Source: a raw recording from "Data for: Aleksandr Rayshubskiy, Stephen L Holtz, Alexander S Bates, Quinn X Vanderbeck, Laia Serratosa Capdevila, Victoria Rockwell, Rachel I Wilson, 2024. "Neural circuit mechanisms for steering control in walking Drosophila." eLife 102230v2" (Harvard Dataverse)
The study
The paper concerns neural circuits for steering in walking Drosophila. The deposit holds 177 volumetric two-photon trials of the central complex, from four experimental and four control flies. Labels suggest GCaMP6f in E-PG compass neurons (60D05) and the ATP-gated channel P2X2 in P-EN1 neurons; controls apparently lack the P-EN1 driver. All of this is inferred.

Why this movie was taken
It is one trial of many (experimental fly 17, trial 11), apparently meant to activate P-EN1 neurons with puffs while imaging E-PG neurons; it was not chosen for its content and may be uneventful. The fly is inferred to be tethered on a ball. Top: green, inferred GCaMP6f; magenta, red detector of unknown source. Bottom: green dF/F of the same field, black-red-yellow-white, 0 to 3.8, relative to each pixel's 20th percentile. 250 frames, 0.2421 s each, 0 to 60.5 s. Inferred puffs at 6.1, 16.8, 29.1, 43.4 and 60.4 s; substance (presumably ATP), dose and site unrecorded. Each frame averages 3 volumes of 16 planes, so depths overlap. Smoothed, no motion correction: brain movement can alter dF/F. Neuropil, orientation and scale are not given; walking is not shown.

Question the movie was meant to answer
Does the level or position of the green signal change over the trial, and is any change related to the puff times?

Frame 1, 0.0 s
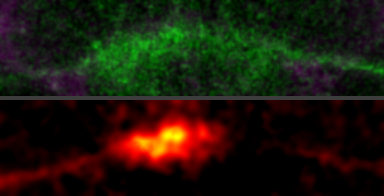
The cells filmed are probably E-PG compass neurons, whose GCaMP6f fluorescence rises with intracellular calcium and so stands in for their firing. From other work, each E-PG neuron arborises in one wedge of the ellipsoid body and projects to the protocerebral bridge and gall (PMC5440168). Recurrent excitation, balanced by broad inhibition, confines activity to one bump whose position encodes heading. P-EN1 neurons receive this signal in the bridge and return it to the ellipsoid body shifted by a wedge, so stronger drive on one side during a turn pushes the bump around. If the inferred labels hold, a puff of ATP should open P2X2 in P-EN1 cells, depolarise them and displace or reshape the E-PG bump.

The compass already appears active, before any puff: baseline-relative calcium is concentrated in one patch that spans the upper part of one flank and the crest of the arched neuropil, while the opposite flank stays near its baseline although it also contains labelled neurites. Activity, rather than uneven expression, is therefore the likelier cause, though brain movement could contribute. A single patch suits the ellipsoid body better than the bridge, where two are usual, but the neuropil is unconfirmed. The weaker signal in the lateral strands may be activity in processes or slight displacement. One frame cannot show whether the bump is stable.

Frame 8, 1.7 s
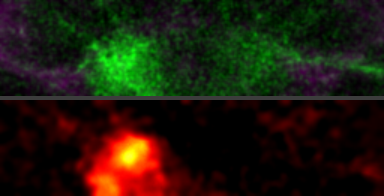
The E-PG population shifts its activity along the arch before any puff, so this change is spontaneous. Calcium that reached toward the crest falls there within about 0.2 s, leaving a more compact bump on the same flank. Activity then spreads down that flank while weakening until 1.5 s, and rebounds strongly by 1.7 s, reaching the edge of the field, so part of the bump may be out of view. The opposite flank stays near baseline, as expected if inhibition still permits only one bump.

P-EN input during a turn probably moved the bump, and its rebound may reflect renewed walking or turning, which raises E-PG activity in other work; behaviour is not shown here. GCaMP6f is fast enough for such a rise. The opposite strand stays in place through the rebound, arguing against large sideways motion, though not a depth shift. The lateral-strand signal's loss by 0.2 s suggests that brain displacement contributed to the first shift.

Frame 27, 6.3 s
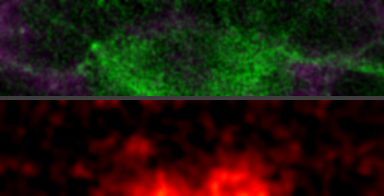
The E-PG compass falls nearly quiet, becomes active again, and then shifts its activity far around the ring just as the first puff arrives. Calcium on the first flank collapses by 2.4 s and is close to baseline across the visible arch at 3.9 s. E-PG drive probably dropped, perhaps as the fly slowed, or the bump left the field. Activity returns near the crest at 4.1 to 4.4 s, drops low onto the first flank by 4.9 s and climbs back to the crest by 5.6 s, as expected if P-EN input rotates a weak bump during small turns.

In the frame containing the inferred puff the fading bump still lies between crest and first flank. By 6.3 s that site is nearly quiet and calcium has risen along the lower edge, most strongly below the opposite flank. The leap takes a single frame and skips the upper opposite flank, so it looks less like a continuing turn than like the bump being displaced, and ATP-driven P-EN1 input could do that. A fast startled turn remains possible. The two lower foci may be one bump cut by the field edge. The red background keeps its place, arguing against sideways movement. Activity at flank, crest and lower edge strengthens the ellipsoid-body reading, with the arch probably part of a ring.

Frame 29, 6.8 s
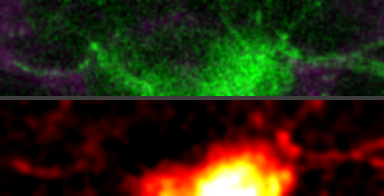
The E-PG population now gathers its activity into one intense bump on the opposite flank, within about 0.7 s of the inferred puff. The two lower foci join by 6.6 s, supporting the idea that they were parts of one bump. The side on the opposite flank then outgrows the other, passing the top of the dF/F scale by 6.8 s and continuing out of the field. The first flank dims and the crest stays at baseline, as expected if recurrent excitation strengthens the leading wedges while broad inhibition silences the rest.

P-EN1 cells driven by ATP could supply this excitation, since P-EN stimulation excites E-PG neurons in other work (PMC5440168). The timing fits, but a turn or faster walking remains possible, and only repeated puffs can separate these. The lateral strands on both sides also brighten. The red background stays in register, so calcium in active E-PG processes is the likelier reason, and a small depth shift could not explain such a strong, one-sided rise.

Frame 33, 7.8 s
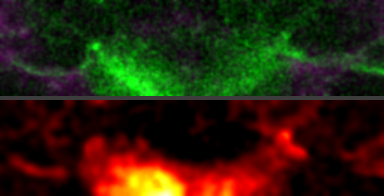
The E-PG compass now hands its activity back to the first flank, undoing the shift that followed the puff. The opposite-flank bump holds to about 7.0 s and weakens slightly by 7.3 s as calcium rises across the lower edge. By 7.5 s the two sides are nearly matched, and at 7.8 s the first flank leads, with activity climbing up it. The crest stays near baseline, so the visible handover runs along the lower edge. The matched peaks could be fading GCaMP6f on one side and new firing on the other, or a bump partly out of view.

The neurite junction beside the opposite flank brightens until 7.3 s and then fades, as expected if active E-PG processes share that bump's calcium. Opposite changes on the two flanks argue against depth movement alone.

In other work, flies displaced by P-EN stimulation turn to restore the original bump position. Such a correction, the end of P-EN1 drive, or an unrelated turn could explain this return.

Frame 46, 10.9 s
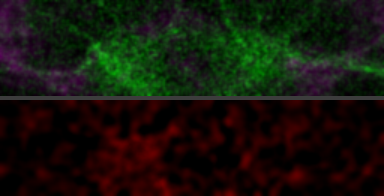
The E-PG compass winds down over about three seconds to near silence. Calcium in the first-flank bump drops steeply by 8.3 s, and by 9.2 s it remains in two similar low foci along the lower edge. By 10.0 s only a faint band is left, nearer the opposite flank. A weak patch then appears on the first flank at 10.4 s, reaching toward the crest, but is almost gone by 10.9 s. GCaMP6f usually decays within a fraction of a second, so this slow fade probably reflects dwindling firing rather than indicator clearance alone.

Excitatory drive to the E-PG cells has probably dropped, perhaps because the fly slowed or stopped, or the bump moved out of view. A similar lull at 3.9 s preceded any puff, so this one need not be a puff effect. The left lateral strand, bright since the puff, fades together with the lower-edge activity, as expected if it carries E-PG processes from those wedges. The red background hardly moves meanwhile, so the earlier silence of the crest was probably real rather than positional.

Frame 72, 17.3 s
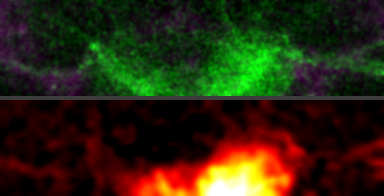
The E-PG compass idles at low activity for over five seconds, then hands its activity across the lower ring and fires strongly just after the second inferred puff (16.8 s). During the lull, weak calcium appears between the crest and opposite flank at 11.9 s, on the first flank at 13.1 s, on the opposite flank near 15.6 s, and low on the first flank at 16.3 s. This probably reflects a weakly driven, drifting bump. The first-flank bump then strengthens modestly until the puff. At 17.0 s activity lies in two foci along the lower edge, and by 17.3 s it exceeds the dF/F scale low on the opposite flank, with a weaker extension toward the first.

This repeats the first response: two lower foci in the frame after the puff, then one intense bump at nearly the same place, from a different starting position. Such timing strengthens the case for a puff effect. In other work, stimulating P-EN neurons at a fixed bridge site sets a predictable bump position; ATP on P-EN1 cells could do likewise. A puff-startled fly walking or turning remains possible. The lateral strands brighten with the bump while the red background stays in register, so brain movement is unlikely to have produced the rise.

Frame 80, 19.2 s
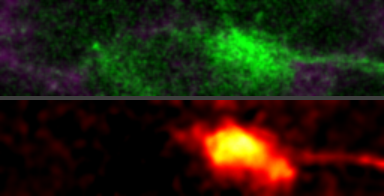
The E-PG compass holds its bump low on the opposite flank until about 1.4 s after the puff, then carries it up that flank toward the crest. Calcium peaks near 17.5 s and is weaker by 18.2 s, while the extension toward the first flank fades. By 18.5 s activity is climbing, and by 19.2 s a compact, strong bump sits on the upper flank with the lower edge nearly quiet. New wedges are probably being recruited as inhibition silences those left behind, since decay alone would not strengthen the upper flank.

The first post-puff bump also stayed about a second, as a brief P-EN1 drive might produce, but it left the other way. Departure therefore probably follows the fly's turning rather than the puff, and this route gives little support to a direct corrective return.

The climb advances in every frame, by roughly a sixth of the ring in a second, so it is a rotation and not a jump. The red background is slightly displaced near 19.0 s, which may distort the bump's shape there but cannot account for a movement already under way.

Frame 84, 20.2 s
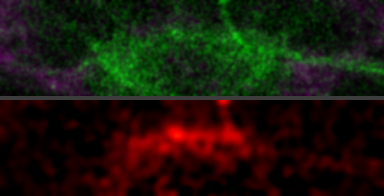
The E-PG compass loses its bump within about a second, and the fading activity slides toward the crest. Calcium drops first low on the opposite flank, while the upper flank stays strong to 19.7 s and extends toward the crest. It then falls steeply, leaving by 20.2 s only a faint band across the crest toward the first flank. The trailing wedges probably lost drive first, as in a continuing rotation, before firing fell across the whole bump. This drop is faster than the fade before 10.9 s and near the pace of GCaMP6f clearance, so firing probably almost stopped, perhaps as the fly slowed.

The strand beside the opposite flank dims with the bump, suggesting that its earlier signal was partly E-PG calcium. A neurite rising from the upper part of that flank stays visible from 19.4 s as activity passes toward the crest, probably because it shares calcium with those wedges; the red background has settled again, so displacement is a weaker explanation. This lull, over three seconds after the puff, resembles the pre-puff one and need not be puff-driven.

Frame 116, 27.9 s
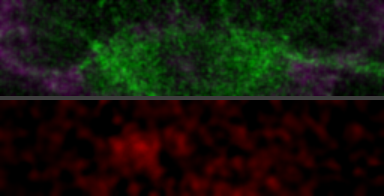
The E-PG compass fires in two brief bouts between lulls, more than four seconds after the last inferred puff, so these are probably spontaneous. The slide over the crest does not simply continue: weak calcium returns to the upper opposite flank at 20.9 s, is shared between both flanks at 21.1 s, and only then gathers on the first flank at 21.4 s. This first bout moves between first flank and crest, peaking at the crest at 22.1 s, and at 22.8 to 23.1 s weak activity spans the crest and upper opposite flank. Small turns in both directions could explain it better than one ongoing rotation.

By 24.1 s the arch is near baseline. A bump then appears within one frame on the first flank at 24.5 s, broadens down that flank by 25.5 s and is almost gone by 26.0 s, leaving only faint patches to 27.9 s. Such abrupt starts and stops suit bursts of walking or turning.

The rising neurite and crest focus brighten when neighbouring wedges do, so they probably share E-PG calcium. Both bouts favour the first flank and crest, whereas both puffs were followed by activity low on the opposite flank, modestly strengthening the case for a puff effect.

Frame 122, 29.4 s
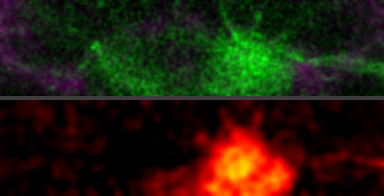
The E-PG compass again gathers its activity on the opposite flank around a puff (29.1 s), for the third time. Beforehand, a modest bump forms on the first flank at 28.2 s and slides to the lower edge by 28.4 s. At 28.7 s weak calcium is shared between both flanks, and by 28.9 s it leans toward the opposite one. The handover therefore probably began before the puff, perhaps with a turn. Calcium then strengthens on the upper opposite flank at 29.2 s and surges by 29.4 s, spreading to the lower edge while the first flank falls to baseline.

ATP-driven P-EN1 input may have amplified and broadened a bump already arriving, with inhibition suppressing the rest. The repeated location strengthens the case for a puff effect, but the early onset weakens this trial as evidence that the puff chose the position. The rising neurites also brighten; one was already visible, so E-PG calcium probably contributes, though displacement may too.

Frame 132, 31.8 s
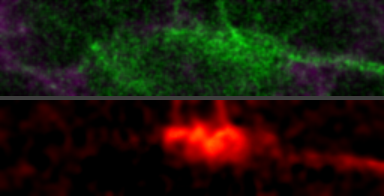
The E-PG compass drives its bump to a peak low on the opposite flank about a second after the puff, then carries it up that flank to the crest. Calcium exceeds the dF/F scale at 29.9 and 30.1 s and weakens by 30.6 s. The upper flank takes over by 31.1 s, and a dimmer bump reaches the crest by 31.8 s. The initial downward shift to the site favoured after both earlier puffs strengthens the case that ATP-driven P-EN1 input pulls the bump there, despite this trial's early onset.

The exit resembles that after the second puff: having probably arrived along the lower edge, the bump does not retrace its route. Continuing rotation therefore fits better than a direct corrective return. The junction beside the flank brightens with the low bump, and the rising neurites with the crest bump, as expected if neurites share their wedges' calcium.

The bump advances in every frame from 30.6 to 31.8 s, covering roughly a quarter of the ring in just over a second, while the red background stays in register. The changing lateral strands therefore more probably reflect different E-PG processes becoming active than brain displacement.

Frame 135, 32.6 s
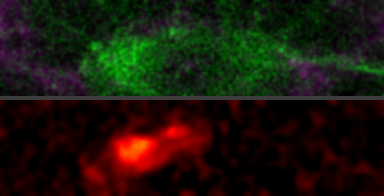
The E-PG compass carries its bump over the crest and down onto the first flank in under a second, continuing the rotation that followed the third puff. Calcium drains from the upper opposite flank by 32.1 s while the crest becomes the peak. At 32.3 s the leading edge reaches the first flank, which dominates by 32.6 s with only a weaker remnant at the crest. P-EN input during an ongoing turn probably excites each wedge ahead while inhibition quiets those behind, since neighbours strengthen in sequence.

The crest focus stays in place as activity passes through it, so displacement cannot explain the movement, though it may contribute to the dimming of the rising neurites.

Since 28.2 s the bump has made nearly a full circuit: first flank, lower edge, opposite flank, crest and back. This strongly supports a ring-shaped ellipsoid body. It also brings the bump near its pre-puff position, but by going onward, which still favours rotation over a direct correction.

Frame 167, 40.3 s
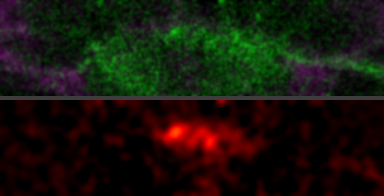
The E-PG compass completes its rotation with two strong bursts on the first flank, then idles while weak activity passes between that flank and the crest. Calcium peaks at 33.8 to 34.3 s and reaches the field's lower edge while the crest and opposite flank are quiet. By 35.0 s a dimmer bump extends back to the crest, but by 35.5 s the first flank fires again about as strongly, before activity slides crestward and fades by 36.2 s. The rotation has therefore stopped near the pre-puff position, with the bump rocking there, perhaps as the fly makes small turns during two bouts of walking.

Activity is faint and spread across the arch at 36.4 s, modest from the crest onto the upper opposite flank at 37.5 s, on the first flank at 38.9 s, and at the crest again by 40.3 s, reaching toward the opposite flank. Small turns with low drive to the E-PG cells could explain this. The small crest focus returns at the same spot each time neighbouring crest calcium rises, while the red background stays in register, so it probably reports local activity more than depth shifts.

With no puff since 29.1 s, these changes are probably spontaneous. None includes a low opposite-flank surge, supporting its link to puffs.

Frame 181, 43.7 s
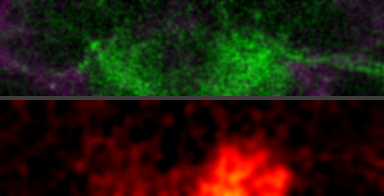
The E-PG compass wanders at mostly low activity, then gathers strongly low on the opposite flank just after the fourth inferred puff (43.4 s). Beforehand, calcium flares in a narrow focus at the crest at 41.5 to 41.8 s, moves to the first flank by 42.0 s, appears weakly on the upper opposite flank at 42.5 s, and returns to the first flank from 42.7 s. Small turns with weak drive could explain this. The crest focus and rising neurite brighten with neighbouring crest calcium while the red background stays in register, so local E-PG activity is likelier than depth displacement.

A small patch on the lower edge toward the opposite flank at 43.2 s is gone by 43.5 s, when the bump sits only on the first flank, so nothing shows the handover starting before this puff. In the next frame, 43.7 s, the low opposite flank dominates and the first flank is dim, while the lateral strands stay similar. A fourth arrival at this site, from a bump on the far side of the ring, strengthens the case that ATP-driven P-EN1 input pulls it there, with inhibition suppressing its rival, although a puff-evoked turn remains possible.

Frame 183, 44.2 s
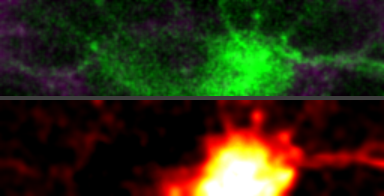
The E-PG compass amplifies its bump in place, without moving on, 0.6 to 0.8 s after the fourth puff. Calcium on the opposite flank climbs steeply by 44.0 s and exceeds the dF/F scale over a broad core by 44.2 s. The first flank drops from dim to near baseline by 44.0 s, as expected if recurrent excitation strengthens the winning wedges and recruits their neighbours while broad inhibition silences the rest. A weaker extension along the lower edge also strengthens, probably at the bump's shoulder.

The time course closely matches the surge after the first puff. ATP-driven P-EN1 input could supply the extra excitation, so the puffs may strengthen the bump as well as position it, though a startled, faster-walking fly could do the same.

The lateral strand and rising neurites on the active side brighten with the bump, much more than the other side's strand. Calcium in active E-PG processes is the probable cause, since the red background does not move as the outlines sharpen.

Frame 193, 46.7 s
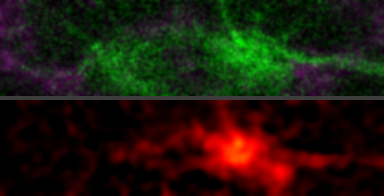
The E-PG compass holds its bump low on the opposite flank until about 1.5 s after the puff, then shifts it up that flank while it fades. Calcium sinks toward the lower edge by 44.7 s and weakens by 44.9 s. By 45.4 s the lower edge has largely drained and the upper flank leads. This hold and upward exit resemble those after the second and third puffs, as if ATP-driven P-EN1 input pins the bump briefly and turning then releases it.

Rotation now runs slowly. From 45.2 to 46.7 s the bump creeps toward the crest at less than half the pace that followed the third puff, dimming as it goes. The fade is too slow for GCaMP6f clearance alone, so firing is probably dwindling as drive falls, perhaps with a weaker turn. A faint band reaching toward the crest and first flank at the end may be spreading weak activity.

As the bump climbs, the bright neurite spots beside the low flank fade and another rising neurite appears. The red background stays in register during this exit, so the neurites probably follow the calcium of their own wedges, and displacement need not be invoked.

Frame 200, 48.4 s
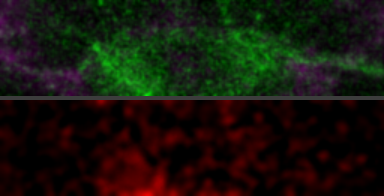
The E-PG compass almost lets its bump die, revives it near the same place, then loses it and begins weak activity on the other side of the ring. Calcium on the upper opposite flank drops steeply by 46.9 s and is faint at 47.1 s. By 47.4 s it rebounds on that flank, reaches the crest as a band by 47.6 s, and contracts back onto the flank by 47.9 s. With this small forward-and-back excursion the slow rotation stalls, perhaps reflecting small turns as drive to the cells briefly recovers.

The bump then dims by 48.1 s and vanishes by 48.4 s, as a modest patch appears low on the first flank while the crest is quiet. Activity probably restarted there or travelled along the unseen lower ring; in other work, bumps can jump between distant wedges when a competing input wins.

The rising neurite's signal dims with the bump, as expected of shared calcium, and displacement would hardly explain opposite changes on the two flanks. Coming over three seconds after the puff, these changes are probably spontaneous.

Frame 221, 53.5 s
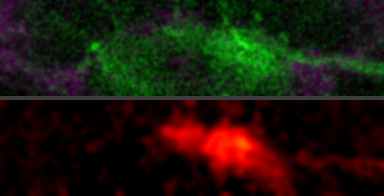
The E-PG compass idles through weak, shifting activity, then fires a strong bump about 10 s after the last puff, so this bout is probably spontaneous. Faint calcium low on both flanks at 49.1 s gives way to a modest first-flank bump by 49.6 s, and the first flank and crest at 50.1 s. It crosses the crest onto the upper opposite flank between 50.8 and 51.0 s. Firing nearly stops by 51.8 s and returns modestly on the upper first flank at 52.5 s. From there the weak bump steps over the crest at 53.0 s and swells on the upper opposite flank by 53.5 s, while the first flank falls quiet. Both crossings run opposite to the post-puff rotations, perhaps with turns the other way, and the second gains strength as it lands.

Strong activity on the upper opposite flank therefore does not require a puff. The low part of that flank is different: it stays weak here, and this bump peaks at about half the dF/F ceiling that the puff-linked surges exceeded. The contrast between puffs and spontaneous bouts thus rests on that low site and on strength. The crest focus comes and goes with neighbouring calcium and without movement of the red background, so the shifts are probably real.

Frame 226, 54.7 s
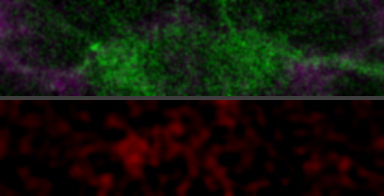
The E-PG compass loses its spontaneous bump within about 0.7 s, and the activity collapses in place instead of rotating away. Calcium on the upper opposite flank weakens from 53.5 to 53.9 s while its peak stays put. The arms toward the crest and down the flank fade too, and only faint activity remains by 54.2 s. This is close to the pace of GCaMP6f clearance, so firing probably almost stopped as excitatory drive fell, perhaps because the fly slowed. No neighbouring wedge strengthens, as it would if P-EN input were carrying the bump onward. The weak signal between crest and opposite flank at 54.4 s, and the faint first-flank patch at 54.7 s, barely exceed flicker, so a restart there is uncertain.

The rising neurite stays clear at 53.7 to 53.9 s as the bump dims, but the red background does not shift, so displacement is an unlikely cause of the collapse. With no puff nearby, this rapid collapse supports the view that the similar one by 20.2 s need not have been puff-driven.

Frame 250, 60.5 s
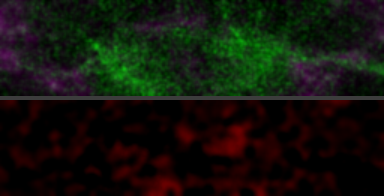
The E-PG compass ends the trial idling, with weak activity passing back and forth around the crest and no strong bump. Calcium is faint on the first flank at 55.6 s, then modest from the crest onto the upper opposite flank from 56.4 to 57.6 s, and back on the first flank at 58.1 to 58.3 s, weakening there by 58.6 s. Small turns with low excitatory drive could explain this. It peaks at the crest at 59.3 s and by 59.5 s spans the crest and both flanks, perhaps a broad, poorly confined bump. The narrow crest focus and its rising neurite brighten together while the red background stays still, so crest E-PG cells are probably active. By 60.5 s most of this has gone, leaving faint patches near the upper opposite flank and low on the first.

The fifth puff falls within this last frame, so its effect is untested. Each of the four preceding puffs was followed, from the next frame, by a surge low on the opposite flank that occurred at no other time, which supports P-EN1 drive. Walking records are still needed to exclude puff-evoked turning.

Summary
E-PG neurons probably form the fly's compass: recurrent excitation and broad inhibition confine their activity to one bump on the ellipsoid-body ring, and P-EN input moves it during turns. The inferred GCaMP6f signal reports this bump. At 0.0 s it lay between the first flank and the crest. It wandered, fell nearly quiet by 3.9 s, and reached the crest by 5.6 s. After the inferred puffs at 6.1, 16.8, 29.1 and 43.4 s, activity surged low on the opposite flank (6.8, 17.3, 29.4 to 30.1 and 44.2 s). It then left along the lower edge by 7.8 s, climbed the flank by 19.2 s, circled over the crest by 32.6 s, or crept up the flank and faded by 46.7 s. Between surges the cells idled (10.9 s) or fired in probably spontaneous bouts (21.4, 24.5, 35.5, 53.5 s). The trial ended nearly quiet at 60.5 s.

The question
Both level and position change, clearly, and in this trial both are tied to the puffs. Each of the four testable puffs was followed, from the next frame (within about 0.4 s), by a surge at the same site low on the opposite flank, wherever activity had been before. There dF/F averaged 3.1 to 3.5 at the peak, but never above 0.5 outside the four seconds after a puff. Weak activity had begun moving to that side before the third puff only. The strong bump at 53.5 s lay higher and was weaker. The fifth puff came too late. The red background stayed in register across the puffs, so brain movement is an unlikely cause, though small depth shifts cannot be excluded.

Other trials show both the support and the limits. In two trials of one control fly, 13 puffs gave no consistent rise and no common position, yet in one of them its E-PG cells repeatedly surged low on the same flank at times unrelated to the puffs, so such a surge needs no P-EN1 activation. In experimental flies 19 and 23, activity after puffs also tended to gather at a common site, but its level rose consistently in only one of three trials, and in fly 23 strong activity began about a second before each logged puff. P-EN1 drive is therefore the likeliest explanation here, but a puff-evoked turn remains possible because walking is unrecorded.

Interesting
First, the bump reached nearly the same site after all four puffs despite different preceding activity. Local P-EN1 activation might impose a fixed position. Confidence in the repeatability is high for this trial and moderate for the cause, with four puffs and only one control fly compared. Moving the pipette to other bridge sites should move the landing site.

Second, after the third puff the bump travelled onward around the ring instead of retracing its path. This could mean sustained turning, or P-EN1 activity outlasting the puff, more than a direct correction. Confidence in the meaning is low, because exits varied in direction and speed. Recording ball rotation and imaging P-EN1 and E-PG cells together would help.

Third, E-PG activity repeatedly fell near baseline, and by 48.4 s it reappeared on the other flank. Drive may drop when the fly stops, perhaps with heading carried by subthreshold activity or reset on restart. The lulls are fairly certain, the jump less so. Motion-corrected imaging of the whole ring with walking records, or E-PG voltage recordings, could test this.

